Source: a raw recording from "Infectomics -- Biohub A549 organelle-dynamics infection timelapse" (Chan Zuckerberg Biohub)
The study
Live A549 human lung adenocarcinoma cells carrying fluorescent organelle reporters are imaged over time on Mantis, a label-free and light-sheet microscope, with and without flavivirus. The collection pairs label-free images with a reporter and an infection sensor. With this marker there are six Zika fields (well C2) and six uninfected fields (well C1).

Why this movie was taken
It is one Zika field (MOI 5, well C2) of that collection, not chosen for what it shows; fields of a well may overlap. Top panel: green = G3BP1, a cytosolic protein that can gather in stress granules; magenta = mCherry infection sensor. From general knowledge, not the record, such sensors are anchored in the endoplasmic reticulum and move into the nucleus when cut by the viral protease. Bottom panel: label-free phase of the same field, one plane. 66 frames, 10 min apart, 3 to 13.83 h after infection (taking the archive's time as the first frame); 0.187 µm per pixel. Fluorescence is a projection that may miss part of the cells' depth, shown at gamma 0.7 with fixed contrast; bright parts can saturate. Bleaching, drift and focus are uncorrected.

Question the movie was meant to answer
Do the distributions of the sensor and G3BP1, and the cells' shape, change over these hours, and if so when and in which cells?

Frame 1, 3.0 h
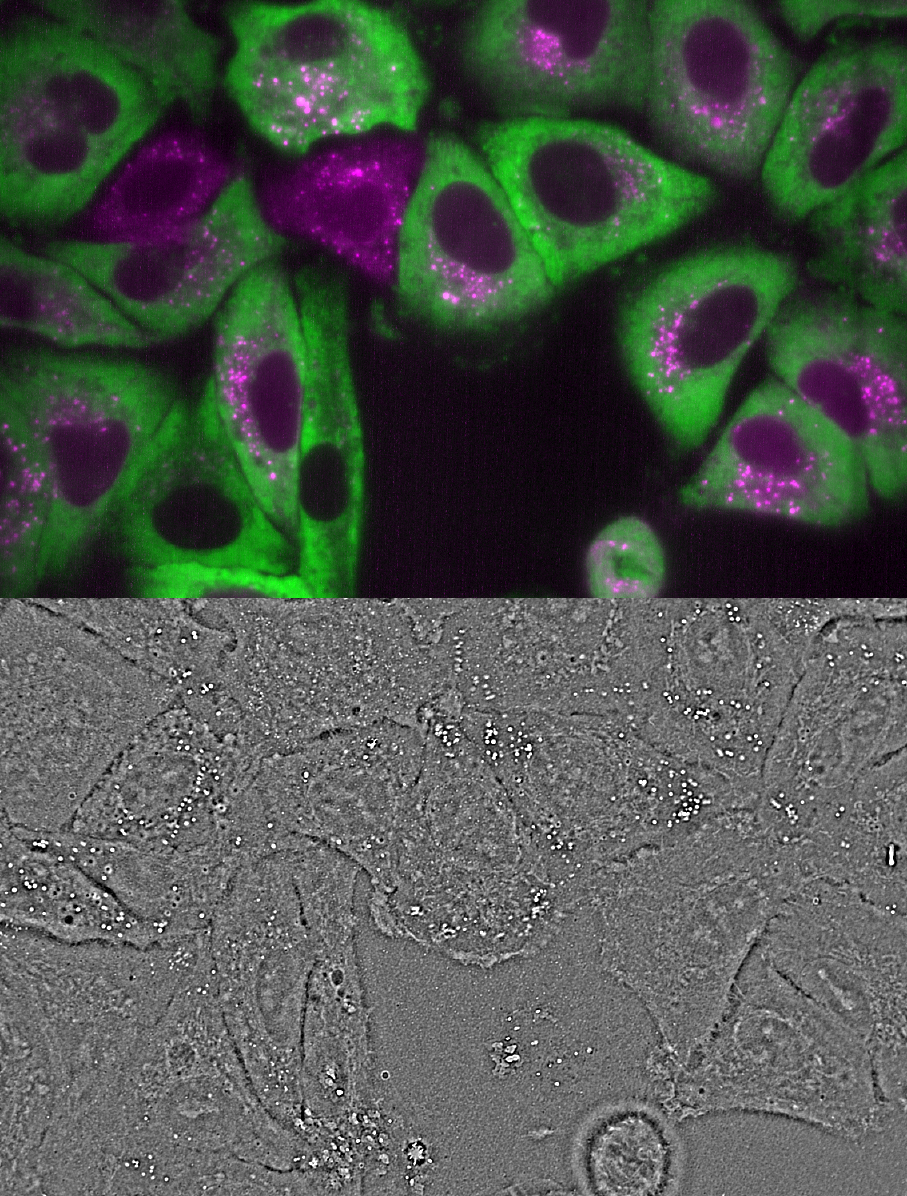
These A549 lung epithelial cells are being watched for the moment Zika takes over their cytoplasm. Zika's RNA genome is translated at the endoplasmic reticulum into a polyprotein, which the viral NS2B-NS3 protease helps cut. If the sensor works as such sensors usually do, that protease also frees mCherry to enter the nucleus. G3BP1 reports a different response: when translation initiation stalls, it can condense with untranslated mRNA into stress granules, although flaviviruses are known to counter this.

At 3 h the cells look largely unstressed. G3BP1 is spread evenly through the cytosol and excluded from nuclei, with no granules visible, and most cells are flat and spread around a cell-free gap. The sensor sits mainly in puncta beside the nucleus, probably lysosomes or aggregates holding acid-resistant mCherry, rather than in an obvious reticulum. Some nuclei, notably in the neighbouring cells to the right of the gap, already hold weak sensor signal. This early it is more likely baseline leakage than protease activity, so only a later rise would indicate infection.

Expression is uneven: two adjacent cells carry sensor but almost no G3BP1 reporter, and a slender cell shows little sensor. One cell in the gap is already rounded, whether dividing, poorly attached or dying.

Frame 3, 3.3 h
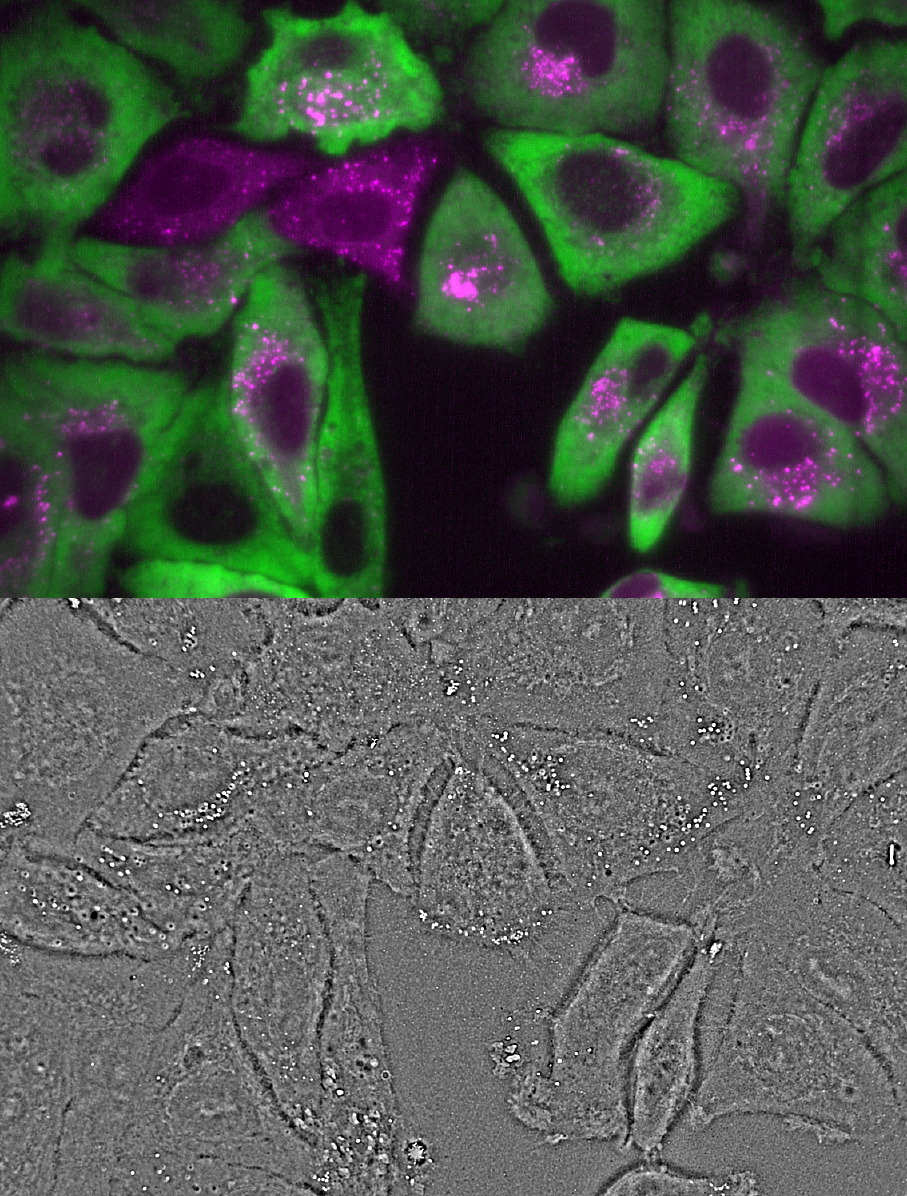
The rounded cell in the gap was dividing, which settles the question in the first note. By 3.2 h two small cells lie end to end in its place, apparently still joined at their tips. The one fully in view has a nucleus that excludes G3BP1 again, and it lengthens as it re-spreads. At least this cell could finish mitosis after virus exposure.

A second cell, at the top of the gap, is probably entering mitosis. Between 3.2 and 3.3 h it pulls away from both neighbours and thickens in phase, while its dark nucleus disappears beneath G3BP1 signal and its sensor puncta bunch together. Nuclear envelope breakdown would let cytosolic G3BP1 in, though cytoplasm lying over the nucleus in the projection could look similar; rounding and division should follow if this is right.

The cell right of the gap narrows and extends a ruffled lamella into open space, probably migrating. No stress granules form, and no clear nuclear sensor rise signals viral protease.

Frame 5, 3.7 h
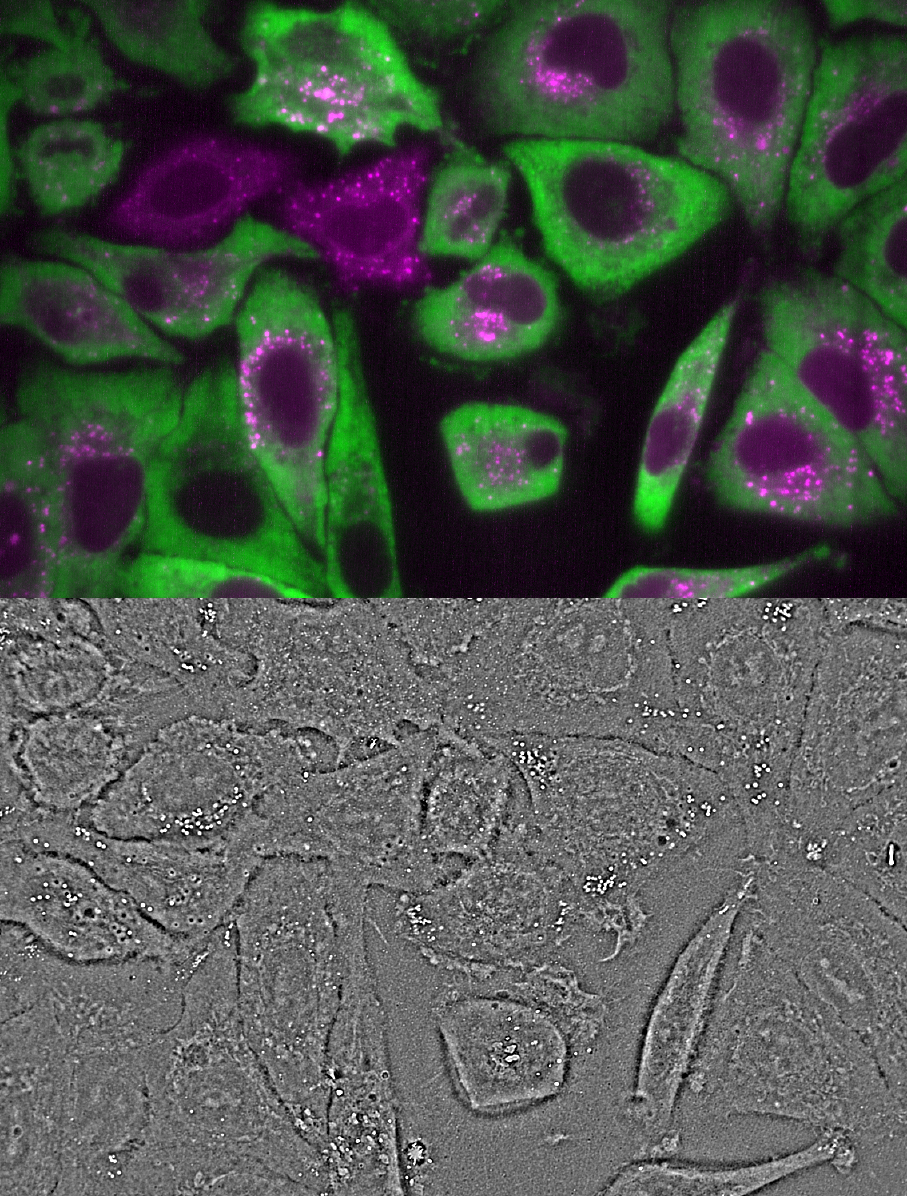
The suspected mitosis at the top of the gap was real: by 3.5 h the cell has become two rounded, blebbing lobes joined at a narrow waist, and by 3.7 h each daughter has a nucleus that excludes G3BP1. The blebs, probably cortical contractility during cytokinesis, largely subside as the daughters begin to flatten. Inheritance looks unequal: the lower, larger daughter keeps most of the bright sensor puncta, consistent with whole vesicles or aggregates being partitioned rather than mixed.

A cell at the far left also rounds up and is replaced by two small cells with dark central bands, probably re-forming nuclei, so several cells in this field still divide after virus exposure.

The migrating cell leaves its slender neighbour, stretches and then compacts farther into the gap. G3BP1 stays diffuse, and no clear nuclear sensor rise appears; faint signal in new nuclei could reflect soluble sensor trapped as envelopes re-form, not cleavage.

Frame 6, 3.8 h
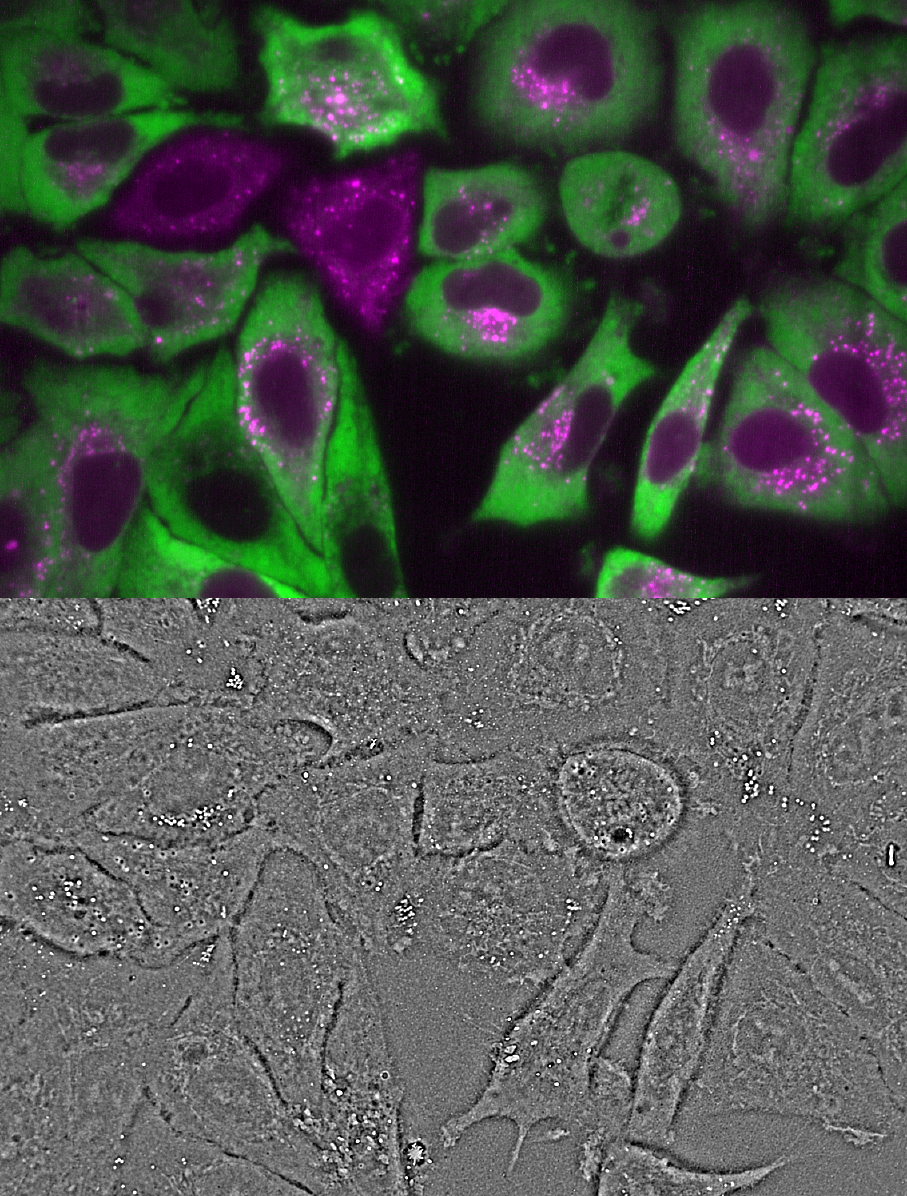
Another cell enters mitosis while earlier daughters return to interphase. The large triangular cell right of the dividing pair had a broad, intact nucleus at 3.7 h. Within 10 minutes it has rounded into a thick, smooth-edged cell, its nuclear outline is gone, and G3BP1 fills it except for a central dark streak. That streak is probably condensed chromosomes in prometaphase or metaphase. The small round void beside it matches a dark phase body and is more likely a vacuole than a nucleus.

The far-left daughters confirm their division: their dark bands have expanded into clear nuclei and both cells have flattened. In the lower daughter in the gap, the lobed nucleus is now kidney-shaped, with sensor puncta packed into its hollow, probably drawn toward the centrosome by dynein.

The migrating cell re-extends from its compact block into a long body with thin processes, so that compaction was transient. G3BP1 remains diffuse, and nuclear sensor shows no convincing rise.

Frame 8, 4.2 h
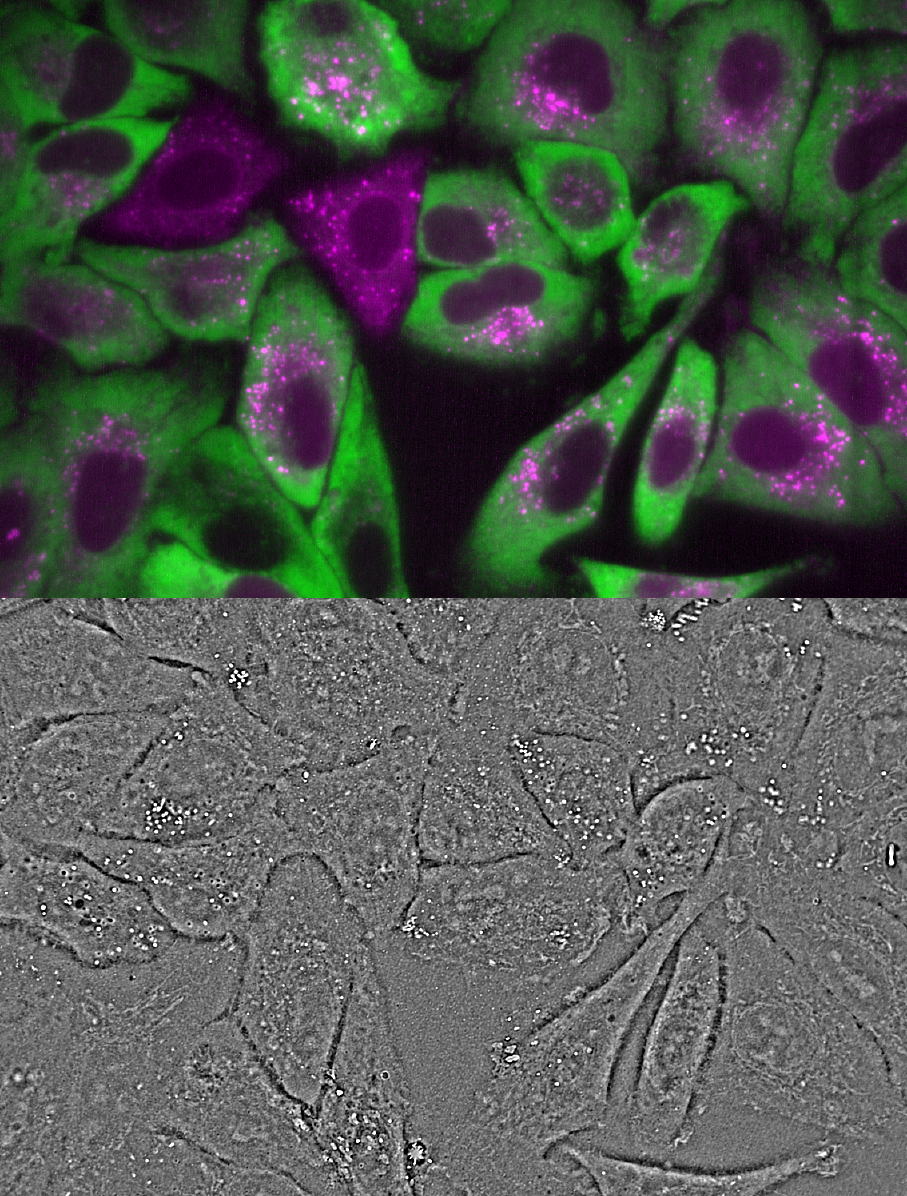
The suspected mitosis right of the earlier pair completes quickly, which supports reading its dark streak as condensed chromosomes. Within 10 minutes the single round cell becomes two compact daughters, each with a small nucleus already excluding G3BP1. By 4.2 h both have flattened into angular cells and their nuclei have enlarged, as expected when chromatin decondenses and nuclear import resumes. Sensor puncta lie across these nuclei in the projection, probably in cytoplasm above or below them, so they are not evidence of cleavage. Both daughters received some puncta, a more even split than in the earlier pair.

The migrating cell now has a clearer axis: a broad sheet spreads into the gap while a long, thin process remains at the opposite end, probably a tail still held by adhesions. Its slender neighbour withdraws its upper tip and shortens.

The lower daughter's nucleus stays strongly indented around its puncta. G3BP1 remains diffuse, with no convincing nuclear sensor rise, so infection is still not evident from these reporters.

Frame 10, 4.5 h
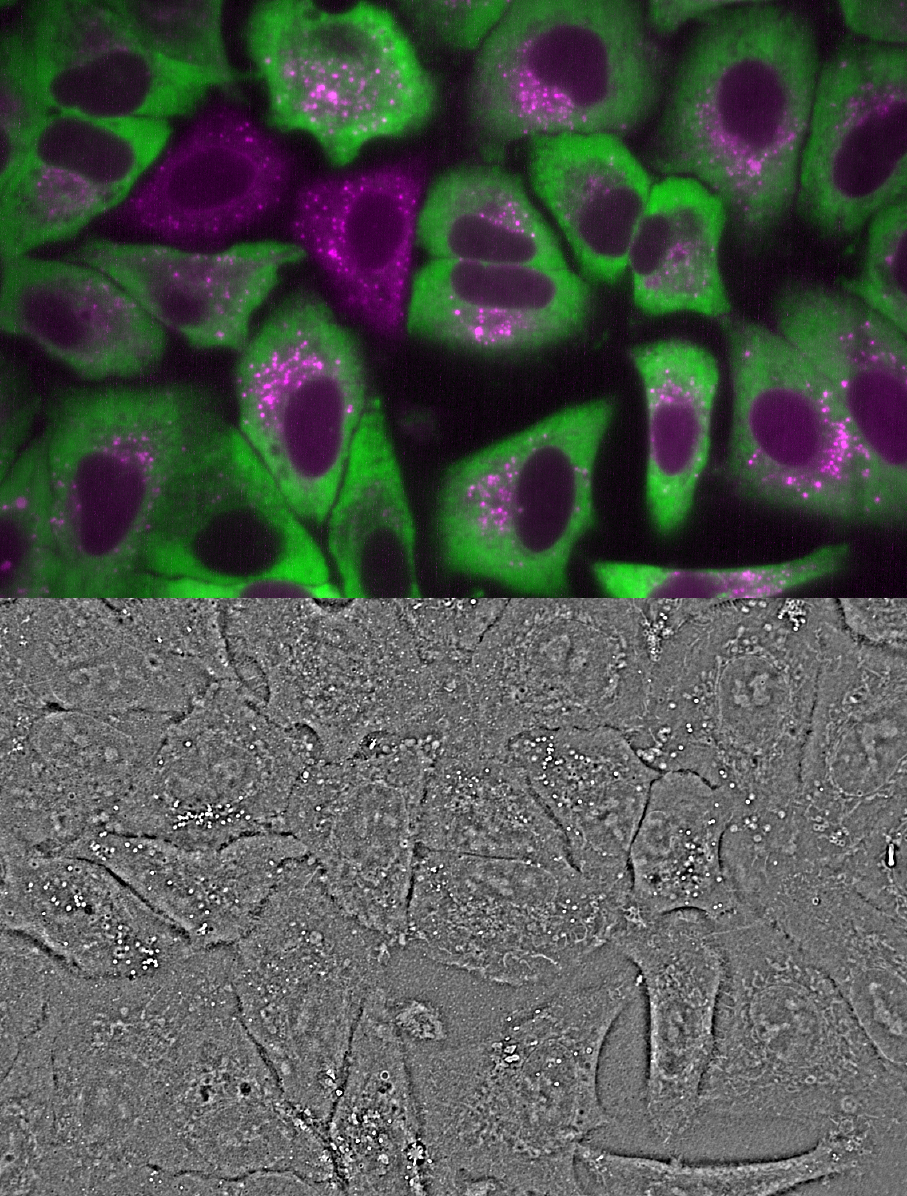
The migrating cell has let go of its rear. Its long tail is gone within 10 minutes, by 4.3 h, and the body broadens into a flat polygon by 4.5 h, as expected when rear adhesions fail and myosin contraction pulls the tail in. This supports the earlier reading of an adhesion-held tail. Its slender neighbour, now free on that side, spreads a blunt upper edge.

Both recent daughter pairs are adopting mirror-image polarity. In the newer pair, nuclei shift toward the shared contact by 4.3 h while sensor puncta collect on the far side. Puncta that overlay these nuclei now lie beside them, so they were indeed cytoplasmic. In the older pair, the nuclei lie parallel along the common border by 4.5 h, with puncta facing outward, and the lower one has lost its deep indentation. Probably the centrosomes and their clustered vesicles have turned away from the new junction.

G3BP1 stays diffuse, and nuclear sensor shows no convincing rise.

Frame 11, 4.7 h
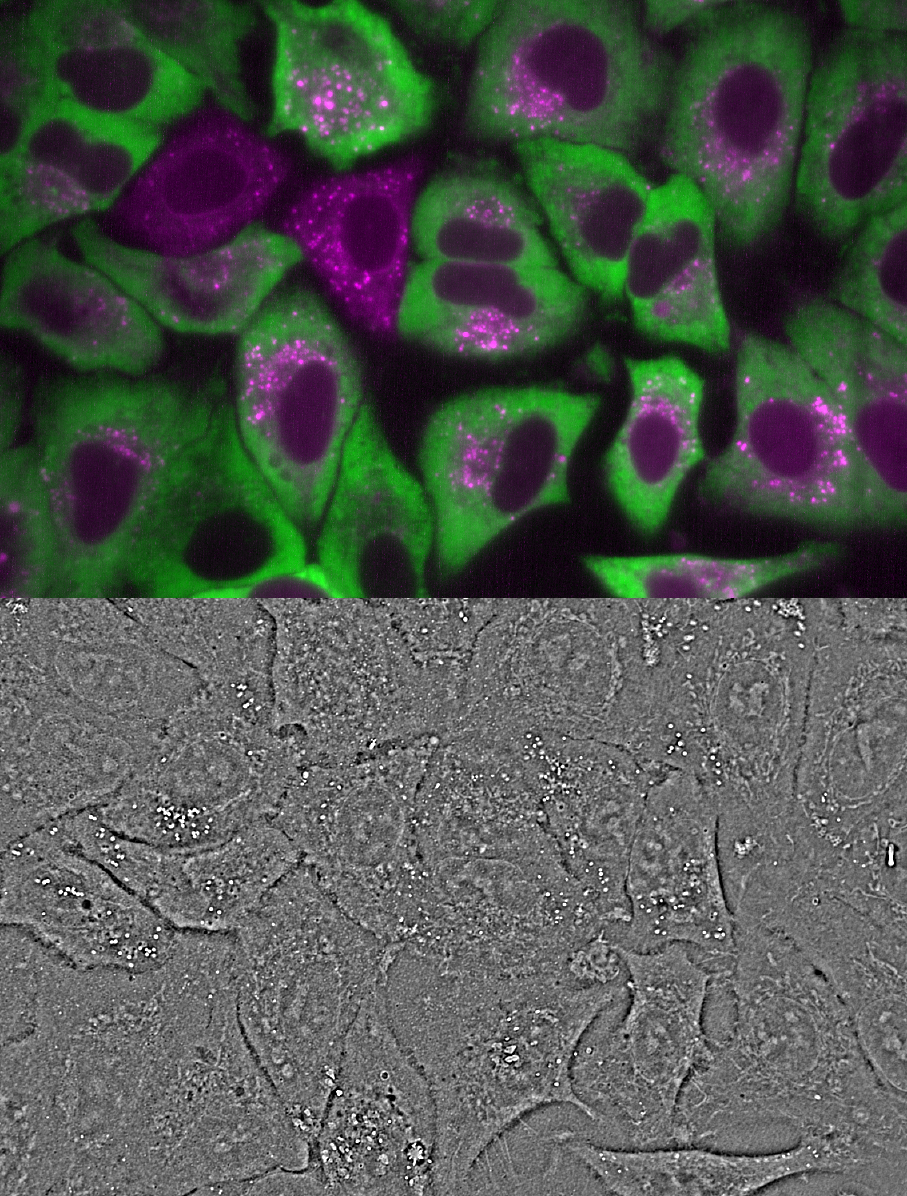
The newborn nuclei are still being reshaped, probably by forces around the clustered vesicles. In the right-hand daughter of the newer pair, the small oval nucleus becomes a larger, two-lobed one within 10 minutes, with its hollow facing the sensor puncta. The older pair's lower nucleus bends again around its puncta, which have gathered into a tighter cluster, so the loss of indentation noted at 4.5 h was only temporary. The lower far-left daughter also develops a notch on its puncta side. Recurrence in three recently divided cells fits soft, newly rebuilt nuclei yielding to the microtubules and vesicles around the centrosome, although the centrosome itself is unlabelled.

The slender cell shortens and widens into a polygon, and its nucleus becomes rounder, consistent with less lengthwise tension. The migrating cell draws in its lower edge, leaving fine threads in phase, probably retraction fibres.

G3BP1 remains diffuse, and no nucleus shows a convincing sensor rise.

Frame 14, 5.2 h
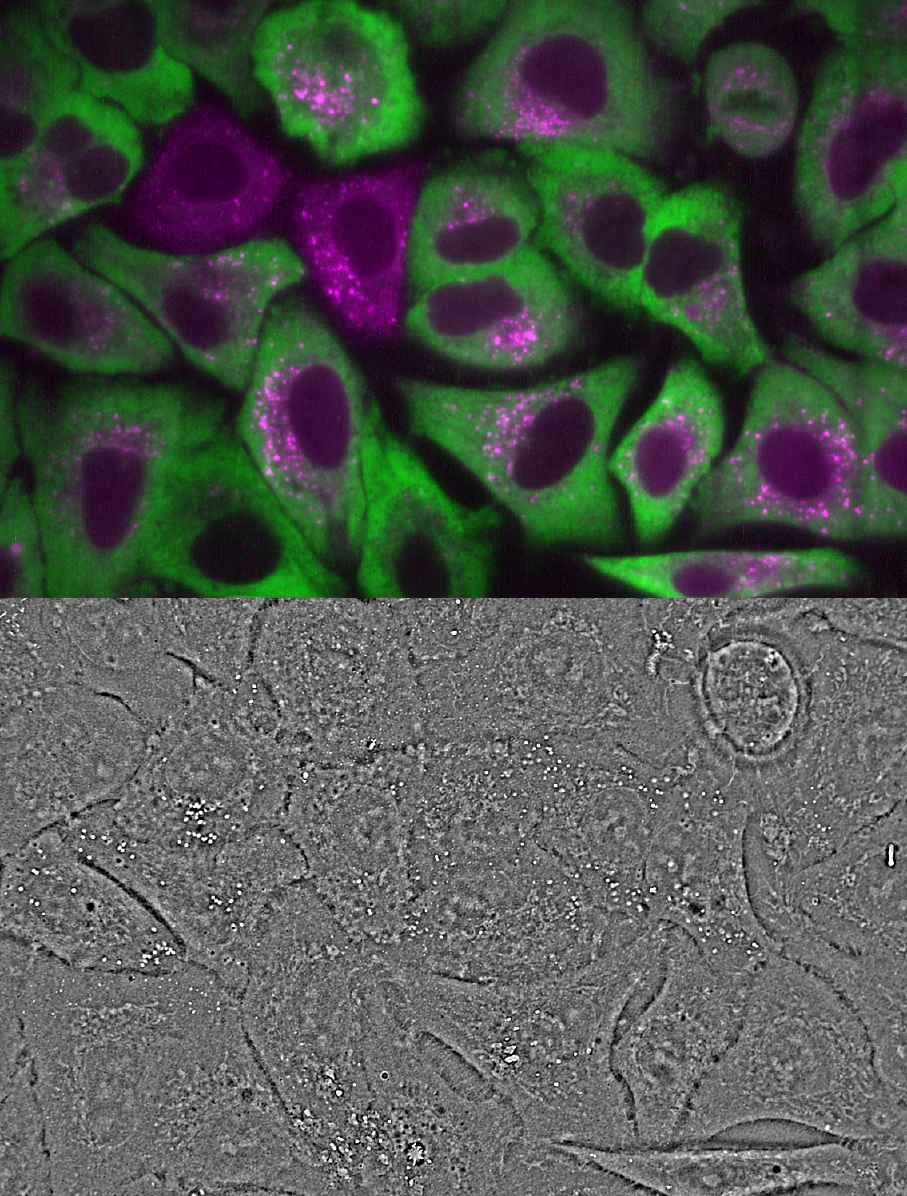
Another cell enters mitosis, so division continues past 5 h after virus exposure. The tall cell near the upper right narrows by 5.0 h with its nucleus still intact. Ten minutes later it is a sphere with a bright phase rim and thin threads, probably retraction fibres, left on the substrate. G3BP1 now surrounds a dark central bar, probably chromosomes in prometaphase or metaphase, and sensor signal flanks both sides, as if membranes or vesicles were excluded from the chromosomes.

The older pair's lower nucleus calls for a correction: by 5.0 h its cleft faces the sister cell, opposite the puncta, so clustered vesicles cannot explain all its deformation. It is smoother again by 5.2 h, as is the bilobed nucleus in the newer pair, so these shapes are transient.

The migrating cell flattens into a broad sheet, while a lower-left neighbour ruffles toward it, narrowing the gap. G3BP1 stays diffuse, with no convincing nuclear sensor rise.

